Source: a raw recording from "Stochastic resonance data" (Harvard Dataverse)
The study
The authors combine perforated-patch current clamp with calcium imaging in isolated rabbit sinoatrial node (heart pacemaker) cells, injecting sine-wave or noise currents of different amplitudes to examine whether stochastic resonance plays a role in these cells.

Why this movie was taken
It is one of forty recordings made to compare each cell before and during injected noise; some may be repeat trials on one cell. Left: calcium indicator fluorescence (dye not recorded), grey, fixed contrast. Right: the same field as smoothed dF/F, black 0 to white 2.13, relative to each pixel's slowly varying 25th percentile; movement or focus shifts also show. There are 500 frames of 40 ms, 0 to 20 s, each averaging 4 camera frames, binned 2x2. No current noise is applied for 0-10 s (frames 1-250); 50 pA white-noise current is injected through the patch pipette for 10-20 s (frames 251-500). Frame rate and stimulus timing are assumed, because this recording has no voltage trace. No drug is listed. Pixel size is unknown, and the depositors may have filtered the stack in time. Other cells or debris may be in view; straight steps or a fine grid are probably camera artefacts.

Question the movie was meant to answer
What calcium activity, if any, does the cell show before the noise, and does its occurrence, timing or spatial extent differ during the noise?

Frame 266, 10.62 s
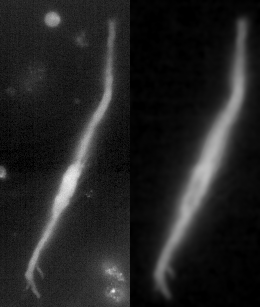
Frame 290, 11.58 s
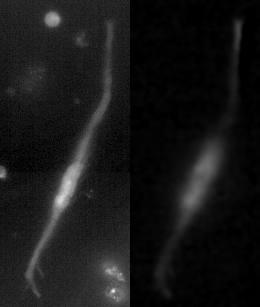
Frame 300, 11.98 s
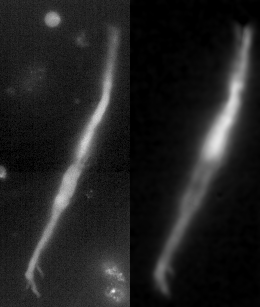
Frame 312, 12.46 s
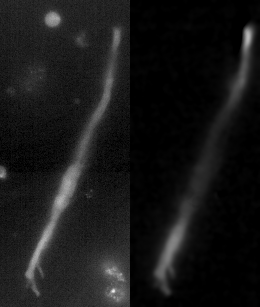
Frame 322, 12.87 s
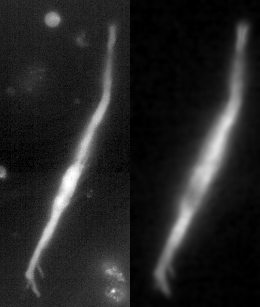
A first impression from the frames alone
Long-short alternation of beats, with body-only releases in the long intervals. Seen: whole-cell transients appear at about 10.62, 11.98, 12.87, 14.47, 15.35 and 18.68 s, giving intervals of about 1.4, 0.9, 1.6, 0.9 and 3.3 s. The long intervals contain an extra body release (11.2-11.6, 13.4-13.8 and 16.3-16.6 s); the two short ones do not. The third and fifth transients, after short intervals, look larger in the inner unforked process than the fourth, after a long one. This is opposite to simple recovery, where longer rest gives a larger response. Inference: a large or prolonged transient may leave the body store overloaded, so it releases again, which spends calcium, delays the next beat and makes it smaller. A beat without this extra release is followed sooner by a larger one. That would be a two-beat memory in store calcium rather than random timing set by the noise. There are only six beats, and an irregular sequence can alternate by chance.

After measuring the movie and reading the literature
Beat alternation not established; releases follow beats in one cell
In one heart pacemaker cell driven by electrical noise, the first four gaps between calcium beats went long, short, long, short, but with six beats this could be chance; each of the six beats was followed within a second by a regional calcium release, and the gap was short in the two cases when the whole cell fired right after it.

The decisive tests cannot be run: recording 587 has no voltage trace and the noise waveform is not available, so what triggers each beat stays untested. 

The cell is nearly quiet for ten seconds and, once 50 pA noise is assumed to begin, produces six whole-cell calcium transients with intervals of 1.32, 0.92, 1.56, 0.88 and 3.36 s. The long-short order is therefore real. So is the order of peak sizes: beats 3 and 5 exceed beat 4 in the upper process and whole cell. It is not general: the lower process is flat, and measured as whole-cell rise above the pre-beat level beat 3 is no larger than its neighbours.

The proposed link fails. Body releases were said to be absent from the two short intervals; both contain a regional release involving the body, at 12.64 and 15.12 s, which runs straight into the next beat. A regional release follows 6 of 6 beats at 0.48-1.0 s, at every detection threshold tried, and no event of this size is detected before the noise. That regularity has a chance probability of 0.001-0.02, in a window chosen after seeing the data. Of eight large releases, four ignite the cell and four fail. Two failures are impure: the event at 11.12 s starts almost synchronously over half the cell during the first beat's plateau, and that at 16.28 s ends in a small whole-cell rise.

The alternation may be chance. Five intervals form a perfect zigzag in 27% of orders, and amplitude against preceding interval gives p = 0.12; only the first four pairs reach 0.04. The sixth beat, after the longest rest and a failed release, exceeds beat 4.

None of five other movies shows the pattern, and only three have enough beats to test it. They also limit my own reading: in 590 no beat (0 of 6) is followed by a release, and in 577 all 18 noise-driven beats start nearly synchronously. The claim therefore covers this one cell.

The best inference, about 55%, is familiar coupled-clock behaviour: stores refill, release regionally and, with the noise, either ignite the cell or fail. The main rival is that noise depolarisations set the beats. Monfredi and colleagues linked post-beat releases to cycle length in rabbit cells (PMC3695077); failed ignition is described in dormant guinea-pig cells (PMC8063038). The source paper reports enlarged releases under noise but, in the parts read, not this sequence. What is left as new is small: region-sized, late, sometimes failing releases in one noise-woken cell. Frame averaging could blur their order within a frame but not create them.

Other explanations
1. Beat times set by depolarising swings of the noise, releases being by-products (~30%). For: beats 1 and 6 synchronous without a large precursor; synchronous small rises at 16.5-18.3 s; synchronous onsets in 577 and 590. Against: 4 of 6 beats here begin at foci. Untestable without voltage or current.
2. Two-beat memory in store calcium (reader's idea, ~8%). For: first four amplitude-interval pairs perfectly inverse (p 0.04); beats 2 and 4, after failed releases, are smaller than 3 and 5 in peak. Against: a release occurs in every interval; beat 6, after a failed release and the longest rest, exceeds beat 4; whole-cell rise of beat 3 is not larger than that of 2 and 4; all-pairs p 0.12; 0 of 5 other movies.
3. Beats 2 and 4 are partly propagating calcium waves rather than action potentials (~20%, can coexist with any of the above). For: slow focal onset. Against: they end in near whole-cell upstrokes.
4. Motion, focus or clipping makes the amplitude pattern (~15% as full cause; concerns amplitude only). For: tip shortens up to 26 px, body nearly clips at beat 5. Against: the integrated whole-cell signal keeps the peak order.

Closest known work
Nearest: PMC3695077 (Monfredi 2013; opened). Same: rabbit SAN cells, 2D imaging, local releases follow each transient, and their timing and synchrony predicts short or long cycles; some end without merging into a beat. Differs: spontaneous firing, small releases (~7 um), no injected noise. Left as new: only a single noise-woken cell in which the releases are region-sized and late (0.5-1 s) and some fail.
PMC13174630 (source; opened): same preparation; no such sequence in the parts read.
PMC8063038 (opened): dormant guinea-pig cells under beta-adrenergic drive show growing releases, small action potentials and 'failed ignition'; different species and stimulus.
PMC3923067 (opened): model of cycle-length restitution giving alternans, skipped beats and memory; no local releases compared in the passages read.
PMC5612473 (guinea-pig releases and cycle length; not opened, abstract only).

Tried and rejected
Simple restitution (bigger after longer rest): rejected, upper process 3.31 after 1.56 s but 5.01 after 0.88 s. Asynchrony alone blunting the spatial mean: row-wise peaks keep the order. Clipping: negligible outside the body. 40 ms aliasing as the cause of 614's amplitude alternation: simulated peak CV 0.037 vs 0.146 measured, and area alternates, though simulated lag-1 is also negative (-0.61), so lag-1 sign alone is no evidence. Projection and averaging: 40 ms frame averages and summing across the cell width can hide brief sparks and blur upstroke order within one frame, but cannot create foci that lead the rest by several frames and are visible in raw frames; possible temporal filtering by the depositors is unknown. The 10 s noise excerpt truncates what follows beat 6. The patch detector failed on 614 and was noisy on 609; those local-event lists were not used. Tip tracking was crude; rows 20-49 were left out of onset analysis.

